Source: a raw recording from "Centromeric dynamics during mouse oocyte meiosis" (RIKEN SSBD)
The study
The collection consists of confocal time-lapses of mouse oocytes, on SUMO, PIAS ligases, Sgo2 and PP2A at centromeres and on centromeric cohesion. Related movies show oocytes expressing CENP-C alone, PIAS1 fused to CENP-C, or dominant-negative (C350S) PIAS1 with or without CENP-C.

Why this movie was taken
It is one of several recordings of oocytes expressing mNeonGreen-CENP-C without PIAS1. It is probably a comparison for the PIAS1 fusions, but the record does not say so. Left panel: fluorescence, a maximum projection of 10 planes 2.7 µm apart; green is mNeonGreen-CENP-C (CENP-C is a centromere protein), magenta is H2B-mCherry (chromosomes). Right panel: transmitted light, middle plane only. The field is 30 µm, 0.068 µm per pixel. There are 58 frames about 15 min apart, from 0 to 857.6 min; 14 are missing and black. The stage at the first frame is not recorded, and no treatment time is given. Jumps of the whole field are probably re-centring. Images are smoothed, with gamma 0.8 and one fixed contrast per channel for this movie; bleaching is uncorrected, so brightness changes need caution.

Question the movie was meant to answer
In an oocyte expressing mNeonGreen-CENP-C, how do the green signal and the chromosomes behave over the recording, and does the oocyte progress through meiosis?

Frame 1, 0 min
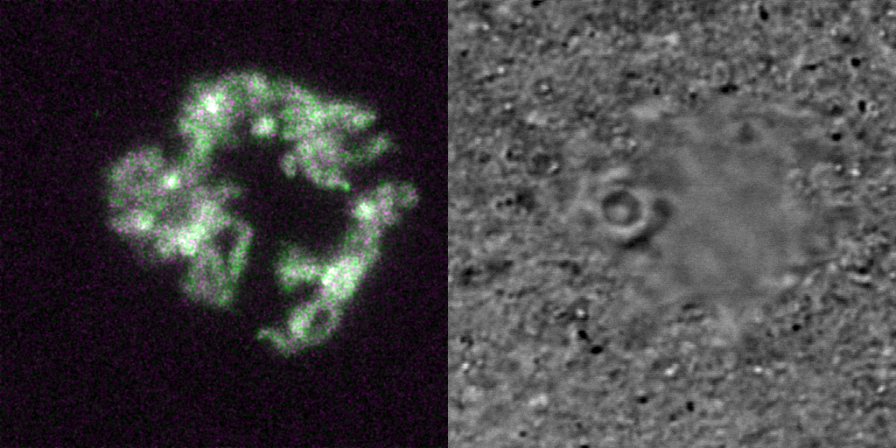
This is a mouse oocyte in meiosis, with 20 bivalents, each a pair of homologous chromosomes linked by crossovers and arm cohesion. Mouse centromeres lie near the chromosome ends. CENP-C normally sits there on CENP-A chromatin and helps build the kinetochore, which binds spindle microtubules. In meiosis I, separase cuts arm cohesin so homologues part, while Sgo2 and PP2A protect centromeric cohesin so sister chromatids stay together until meiosis II. The recording tests whether an oocyte carrying extra tagged CENP-C, without the PIAS1 fusion, completes these steps.

The oocyte is probably in early prometaphase I, soon after nuclear envelope breakdown. The chromosomes have condensed into thick strands, some enclosing small loops as crossover-linked bivalents can, and form a broken ring about 20 µm across. No nuclear boundary is evident in transmitted light, and an organelle-poor zone overlaps the ring's centre, perhaps where the spindle is assembling; microtubules are unlabelled. The small ringed body beside it could be a vesicle or nucleolar remnant.

CENP-C is not confined to centromeres: it coats the arms along with H2B, with brighter patches and one discrete dot at a chromosome tip. Excess protein binding chromatin is a likely reason. Some patches may simply be overlapping chromosomes in the projection.

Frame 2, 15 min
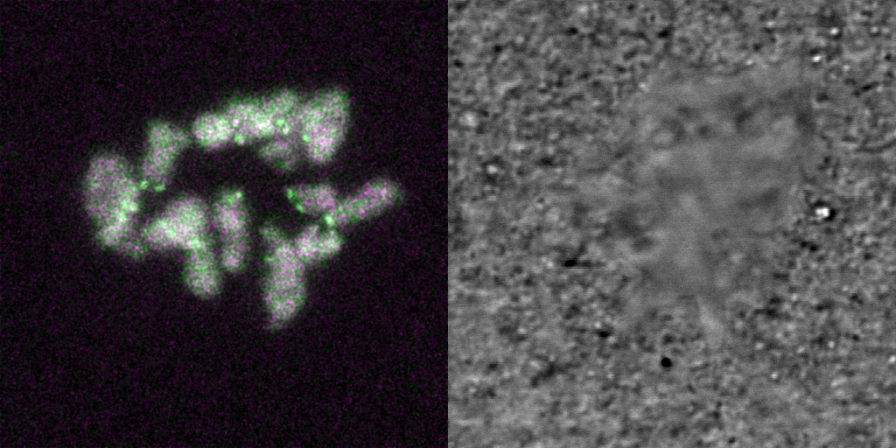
The oocyte is moving further into prometaphase I, and its bivalents have compacted sharply in 15 minutes. The loose strands and small loops have become short, thick, smoother-edged rods, several now separately visible. Condensin probably drives this shortening, which makes bivalents stiff enough to be moved by the spindle.

Centromeres have also become distinct: small CENP-C dots, some in pairs, now sit at chromosome ends and edges, many facing the inside of the ring. In other mouse oocytes, early bivalents form a belt around the growing spindle with centromeres facing inward, and this arrangement fits that, although the spindle is unlabelled. CENP-C still coats the arms, but more weakly relative to H2B; some may have left the arms, making the centromeres easier to see.

The ringed body is gone from the transmitted-light plane. It may be a nucleolar remnant that dispersed, or it may have left focus. The organelle-poor zone persists. Homologues show no clear separation.

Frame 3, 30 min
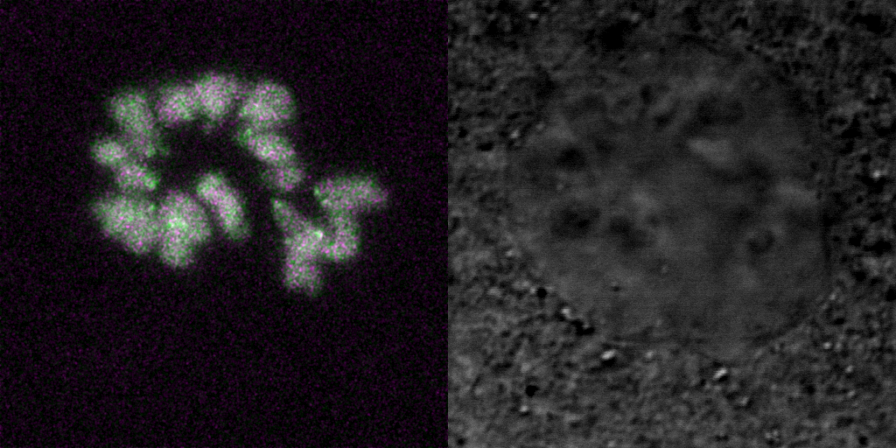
The oocyte is still in prometaphase I, with its bivalents arranged around an open centre. The crowded upper arc has resolved into separate, rounded bodies and the central gap has widened. The bivalents are probably still compacting and being pushed outward by a growing microtubule mass, although rotation could also make rods look shorter. No plate has formed and no homologues have clearly parted.

The organelle-poor zone is now a rounder, better-defined region about 20 µm across, edged by granular cytoplasm and overlapping nearly the whole ring. Early spindle microtubules could be excluding organelles, or this could be the former nuclear area seen at a better focal level. Its sharp edge need not mean an intact envelope: in two sibling oocytes of the same set, a similarly sharp-edged zone is seen after the nucleus has disappeared and the chromosomes have condensed.

CENP-C still coats the arms, but fewer centromere dots stand out, a few of them at inner edges of the ring. Such small dots can fall between the widely spaced planes, and H2B and CENP-C are both somewhat dimmer in this frame, so this need not mean CENP-C has left centromeres.

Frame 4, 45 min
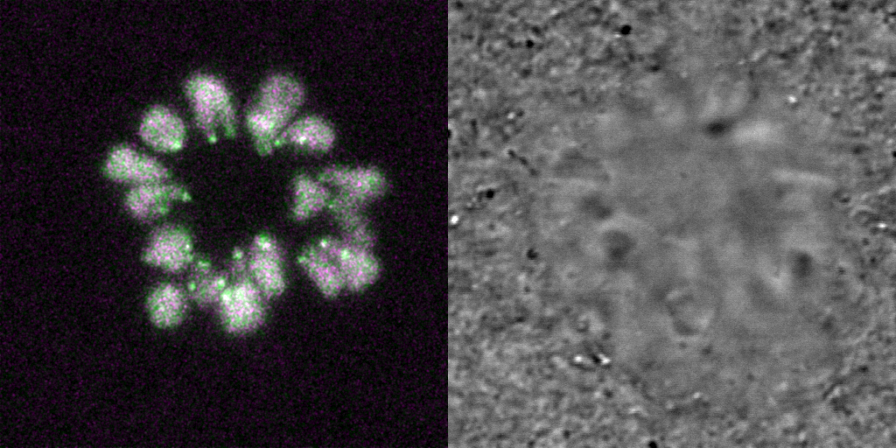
The oocyte has organised its bivalents into a rosette typical of the prometaphase belt. The previously uneven ring is now nearly continuous around an open centre about 8 µm wide, with most bivalents pointing inward like spokes. CENP-C dots mark many inner tips, while the bulky arms face outward. One bivalent sends two prongs inward, at least one tipped by a dot, probably its two homologous centromeres joined through the arms. No homologues have clearly parted.

In other mouse oocytes, chromokinesins push arms off the microtubule mass while kinetochores engage its surface, mostly from the side before stable end-on attachment. Such a mass probably fills the gap here, seen roughly along its axis, though it is unlabelled.

The dots' return supports poor sampling or focus, rather than CENP-C loss, at 30 min; CENP-C still coats the arms. The organelle-poor zone persists with a more diffuse edge, which could reflect mixing cytoplasm or focus.

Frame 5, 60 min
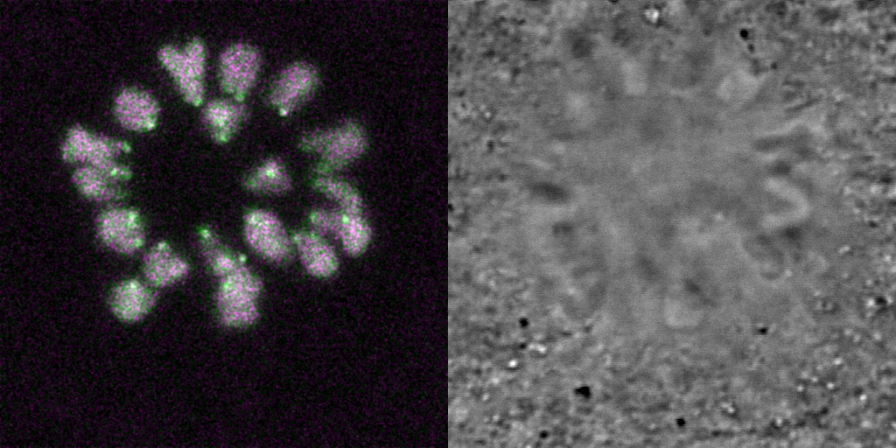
The oocyte remains in prometaphase I, and its bivalents are spreading around the belt. The ring has widened slightly, to about 20 µm, and crowded clusters have opened into roughly 17 or 18 separable bodies. That count is close to the 20 intact bivalents expected, so these gaps probably reflect neighbours moving apart, not homologues separating. Growth of an unlabelled microtubule mass, with chromokinesins pushing on the arms, could explain the spreading. Two bodies lie inside the ring and may sit above or below the main belt.

Many CENP-C-marked tips still point inward. One lower bivalent extends a thin, CENP-C-tipped prong toward the centre, and an upper one tapers to an inner tip while its arms splay outward. Kinetochores may be drawing centromeric ends along microtubules, although rotation could produce similar shapes.

CENP-C looks weaker on the arms relative to H2B, suggesting gradual loss from the arms, but bleaching could also contribute. No metaphase plate has formed.

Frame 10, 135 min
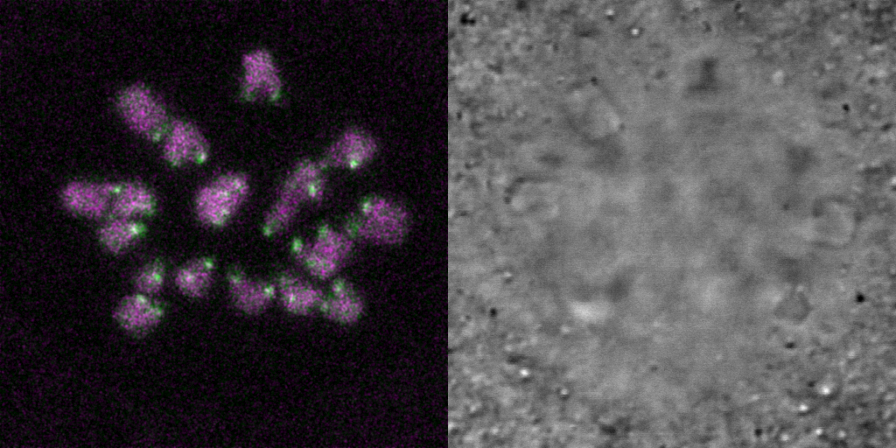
The oocyte is still in prometaphase I, but its belt is giving way to a less orderly arrangement. The open ring lasts through 105 min as bivalents shift locally; by 135 min it is irregular, with one bivalent in the former gap and another isolated at the edge. Attachments are probably being tested and replaced as the unlabelled spindle elongates or turns, although a changing viewing angle could contribute.

One bivalent right of centre is now drawn out, with CENP-C at its inner tip and again toward the other end. Some lower bivalents also carry dots on opposite sides, instead of two facing inward. Homologous centromeres may be starting to be pulled toward opposite poles while crossovers and arm cohesion hold, but overlap could mimic this. There is no plate and no clear homologue separation.

Arm CENP-C has fallen by about half since 60 min, while centromere dots have kept most of their contrast. This favours loss of a loosely bound arm pool, because bleaching alone should dim both. H2B on the arms has itself dimmed by about a fifth, so a rising H2B signal does not explain the falling ratio.

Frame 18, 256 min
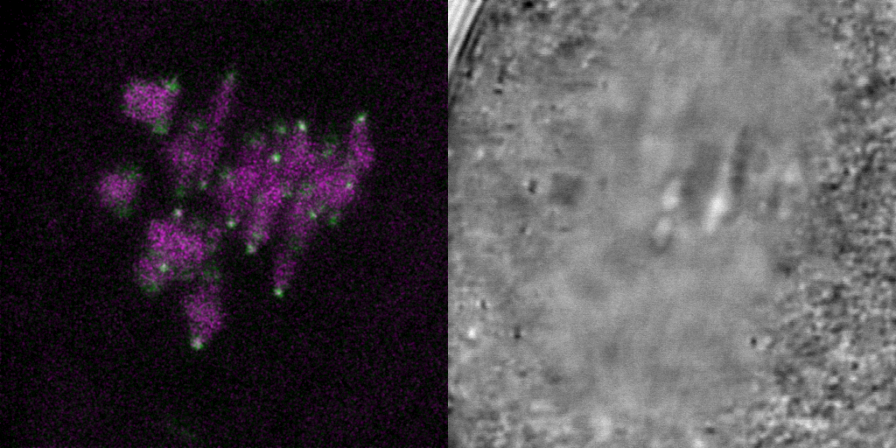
The oocyte has moved from the belt into late prometaphase I, with most bivalents now stretched between opposite spindle poles. The arrangement was still mixed at 150 min, but by 196 min many bivalents lay parallel, with CENP-C dots at opposite ends; some are now drawn into rods roughly 7 µm long. Homologous kinetochores have probably gained end-on attachments to opposite poles, with crossovers and arm cohesion resisting the pull. This strengthens the earlier suggestion of biorientation. The organelle-poor zone has also lengthened along this axis, consistent with an elongated, unlabelled spindle.

Alignment remains incomplete: many bivalents crowd into an oblique, staggered band, while several lie apart, including two compact ones at its edge. They may be less tense or tilted in depth. No sets of homologues have parted.

Diffuse arm CENP-C is now very weak, but centromere dots persist. The oocyte's edge came into view beside the bivalents from about 196 min and lies roughly 17-18 µm from their centre, only slightly nearer than at first. That distance does not depend on re-centring, so it suggests at most a small approach to the cortex, which a change of focal level could also mimic.

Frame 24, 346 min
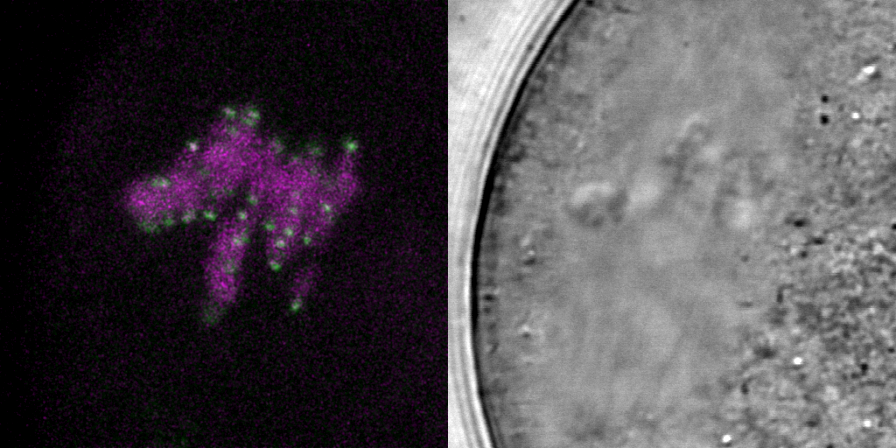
The oocyte is still trying to align stretched bivalents, and they have now gathered into a more compact but crooked band. Through 331 min they remained parallel and staggered, with CENP-C at opposite ends, consistent with homologous kinetochores pulled toward opposite poles. Faint streaks running the same way, probably spindle fibres, support that axis.

Most of the gathering came between 301 and 331 min, when the scatter of bivalents along the spindle axis fell from about 16 to 12 µm. In the last 15 minutes the mass has mainly bent and overlapped: CENP-C dots lie along its two long edges, while an elongated group and a small CENP-C-tipped body project below. Balanced pulling and chromokinesin forces may be drawing bivalents toward the equator, although spindle rotation could also bring them into overlap. It is at most late congression, not a clean metaphase plate, and no two sets of homologues have parted.

The nearest bivalents have stayed roughly 6 µm from the oocyte edge since 271 min, and the bivalents' long axis runs roughly along that edge. The spindle therefore seems to lie beside the cortex, not to point at it. Centromeric CENP-C persists while the arms remain nearly free of it.

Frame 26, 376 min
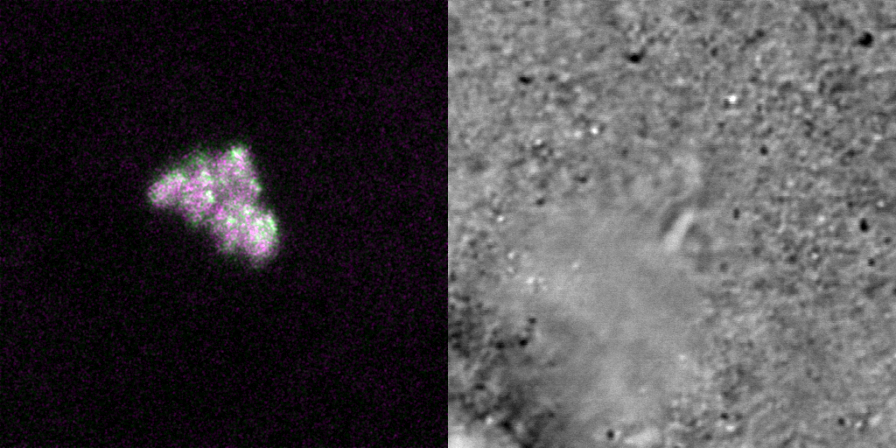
The oocyte has probably gone through anaphase I, leaving one set of separated homologues as a compact telophase-like mass. The stretched bivalents with CENP-C at opposite ends are gone. In their place is a single lobed clump about 9-10 µm long, much smaller than the roughly 16 µm array and with denser H2B. Separase cutting arm cohesin, followed by late-anaphase compaction, would explain this.

The field shows no second set, so segregation is inferred. The clump lies at one end of an organelle-poor zone running toward what may be the oocyte edge, so the partner set could lie that way, outside the field. Collapse of unsegregated chromosomes remains possible, as does a tracking shift, since the cytoplasm in view has changed completely.

CENP-C again coats the chromatin, with only a few brighter foci. Compaction would concentrate both labels, but CENP-C has risen relative to H2B, suggesting rebinding, perhaps as CDK1 activity falls at meiotic exit. Its earlier loss from arms therefore looks reversible.

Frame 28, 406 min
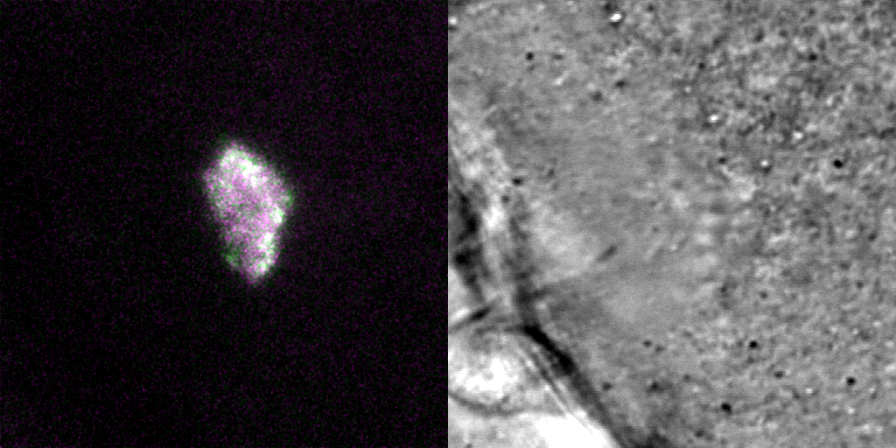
The oocyte is probably finishing meiosis I by setting up the first polar body. By 391 min the retained chromosomes had pulled into a thin, curved plate about 10 µm across, its hollow side facing an organelle-poor, faintly streaked zone that runs to the cortex. CENP-C is strongest along the outer curve, as expected if kinetochores led the arms toward the inner pole. This strengthens the case for anaphase I over collapse.

At 406 min membrane-like boundaries meet at the oocyte edge, and a fine dark line runs from there into the organelle-poor zone. It could be a closing furrow or a midzone microtubule bundle, and the rounded material outside could belong to a polar body. No partner chromosomes are in the field, so extrusion remains unproven.

The chromatin has meanwhile broadened to about 6 µm, through tilting or early rearrangement for meiosis II. It remains compact, with no sign of a nucleus, and CENP-C still coats it.

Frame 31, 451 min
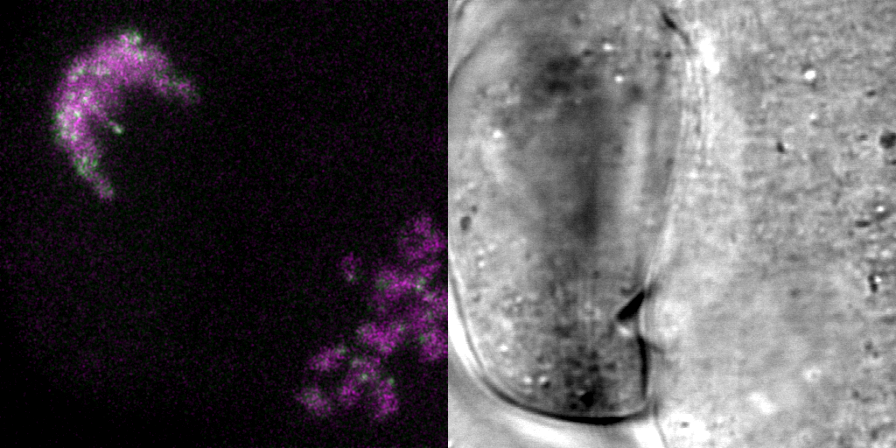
The oocyte has now completed the first meiotic division: homologues lie in two separate sets, and a first polar body is bounded off beside the oocyte. One set forms a curved crescent inside the polar body, and the other lies about 24 µm away in an organelle-poor part of the oocyte. This rules out collapse at 376 min and confirms anaphase I, although the cut itself fell between frames.

The retained chromosomes have opened from a compact mass into a loose cluster of distinct bodies, with no nucleus, fitting direct entry into prometaphase II. They are probably dyads, sister chromatids held by protected centromeric cohesion, but the field edge prevents a count. The polar-body set stays condensed and merged, with a small CENP-C-bright body in its hollow, perhaps a trailing centromere.

CENP-C has fallen sharply relative to H2B, most clearly on the oocyte's chromosomes, where dots remain. Its arm coating therefore looks transient, consistent with CDK1 rising again, though CDK1 was not measured.

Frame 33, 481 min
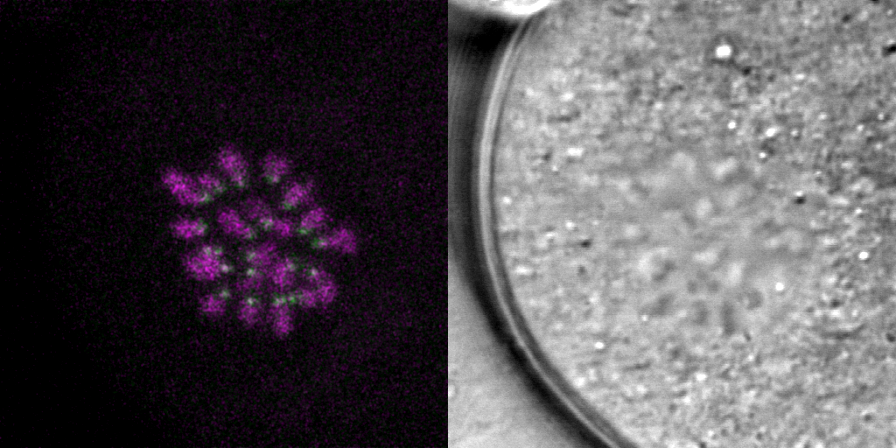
The oocyte is in prometaphase II, and its retained chromosomes have spread from the loose cluster into a rosette about 13 µm across. The whole set now fits in the field, and roughly 18-20 bodies can be counted, close to the 20 dyads expected. Sister chromatids have therefore probably stayed together, as centromeric cohesion protection predicts. Overlap limits the count, and it cannot detect a chromosome swapped between oocyte and polar body.

CENP-C dots, some paired, sit at one end of many bodies, whereas the stretched bivalents of meiosis I carried them at both ends. Most of the outer dyads point their CENP-C ends inward and their arms outward, as in the earlier belt. A new unlabelled spindle, seen near its axis, probably organises them; sister kinetochores are not clearly stretched apart and no plate is evident.

The arms are almost free of CENP-C, strengthening the view that their telophase coating was transient. The polar body lies outside this re-centred view.

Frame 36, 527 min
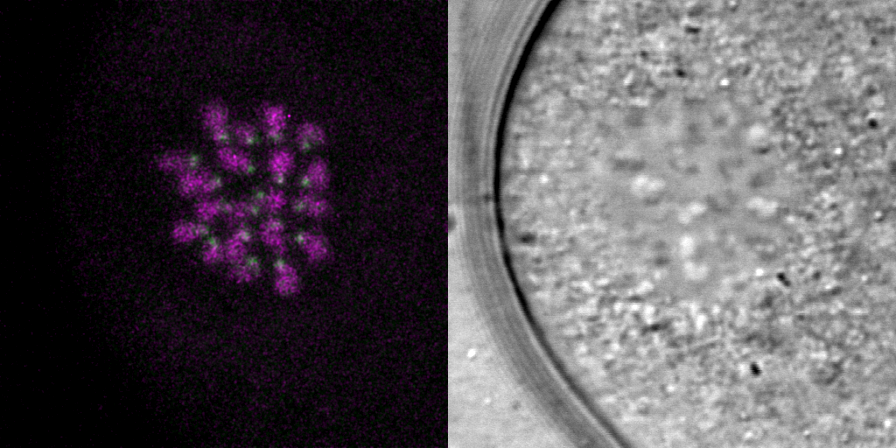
The oocyte is still holding in meiosis II, and its dyads keep exchanging neighbours without separating. They grouped unevenly, with a few outliers, through 512 min, but by 527 min they fill an evenly spaced disc about 11-13 µm across. Microtubule attachments are probably still being adjusted, although spindle tilt could also change the spacing.

Roughly 20 bodies can be counted, supporting the earlier estimate and the view that sisters remain paired. CENP-C dots still mark one end of many dyads, mostly the inner end in the outer ones, and the arms remain nearly free of it.

A filled disc with arms outward could be prometaphase II or a metaphase II plate seen from a pole; the flattened projection cannot separate these, so the stage is less certain than I stated. The chromosomes remain in an organelle-poor zone, about 7-8 µm from the visible oocyte edge, with no net approach to it. No anaphase II is visible. In other mouse oocytes, metaphase II arrest normally lasts until fertilisation.

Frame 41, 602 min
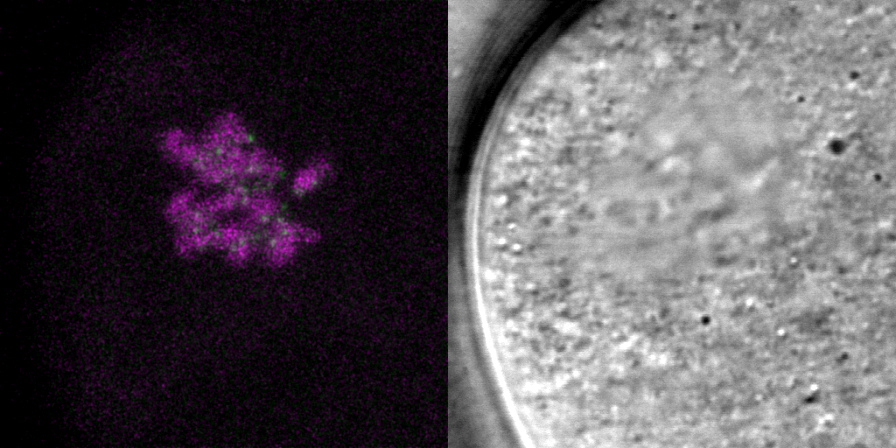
The oocyte remains in meiosis II, but its dyads have lost their orderly rosette and crowded together. Through 557 min they stayed mostly separate, with CENP-C ends inward and arms outward, although one had begun to project from the rim. By 602 min they overlap in two irregular bands that still meet in places, with one dyad set apart. The spindle has probably turned or tilted, stacking dyads along the line of sight, although shifting attachments could also have drawn neighbours together. The organelle-poor zone now looks more elongated and oblique, which fits a turn.

The bands do not look like separating sisters: CENP-C dots are scattered within them, many near the gap, not leading two groups outward. A flat plate seen edge-on should look thin, yet the group is still about 10-11 µm across both ways. This leans toward incomplete alignment, although a partial tilt cannot be excluded. The chromosomes have not approached the visible cortex. H2B is no dimmer than at 557 min, but its outlines are softer, as overlap in depth or slight defocus would produce.

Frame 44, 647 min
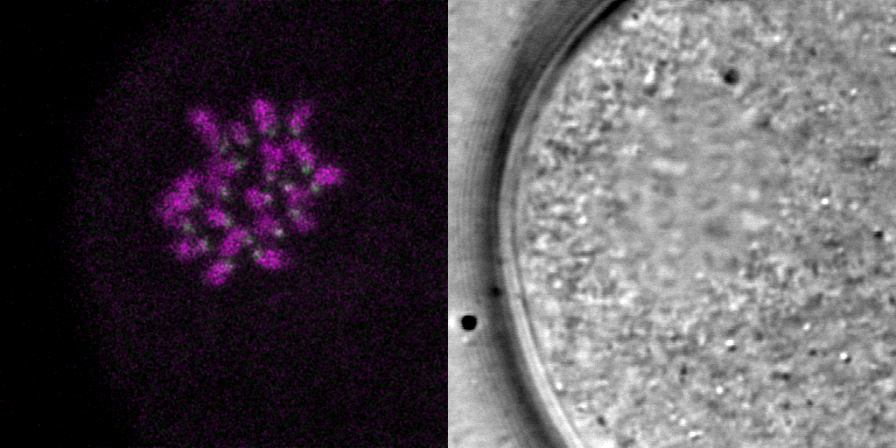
The oocyte is still holding in meiosis II with its sister chromatids together. The crowding at 602 min was temporary: by 617 min the two bands had opened into individual dyads, and by 647 min these fill a well-spaced disc about 12-13 µm across. Roughly 20 bodies can be counted, and CENP-C still marks one end of many of them, pointing inward in most outer dyads.

This quick recovery, together with a rounder organelle-poor zone, favours the whole spindle rocking and returning to a near-polar view, though dyads also changed neighbours. The 602 min arrangement is therefore weaker evidence for incomplete alignment than I suggested. Chromosome outlines have sharpened again while H2B brightness has changed little, so the softness at 602 min came from overlap or focus and not from decondensing chromosomes.

The nearest dyads are now about 6 µm from the visible oocyte edge, down from about 9 µm. That could be drift toward the cortex, but the edge is focused differently. No anaphase II is visible, which fits late prometaphase II or metaphase II arrest.

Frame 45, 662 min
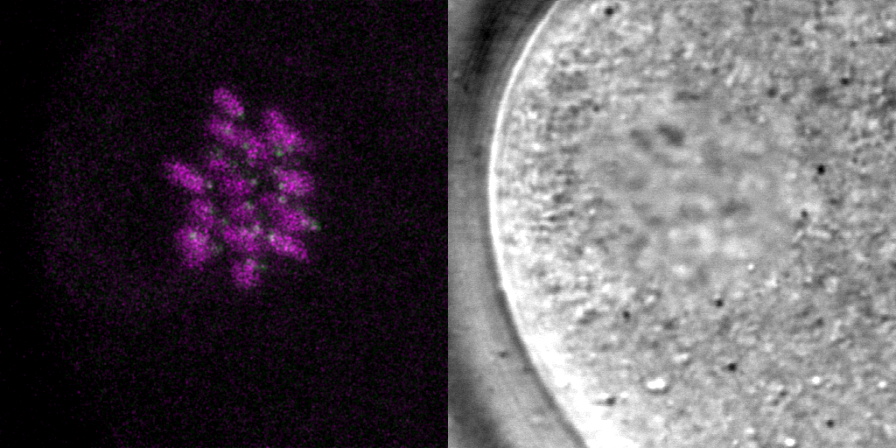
The oocyte is still holding in meiosis II, its dyads shuffling locally while sister chromatids stay together. The set has narrowed from about 12 to 10-11 µm across and lengthened slightly, crowding some neighbours, but about 18-20 bodies can still be made out. A slight spindle tilt or turn, or attachment adjustments, could produce this. CENP-C dots remain at one end of many dyads, mostly the inner end in outer ones, and the arms stay nearly free of it.

Several dark bodies in the organelle-poor zone now coincide with dyads from different parts of the disc, so these dyads probably lie near the same focal plane. This favours a fairly flat, metaphase II-like plate seen near its pole, although the depth of focus cannot exclude a shallow belt.

The nearest dyads are now about 8 µm from the visible oocyte edge, which is focused differently, so the possible cortical drift at 647 min is not supported. No anaphase II is visible.

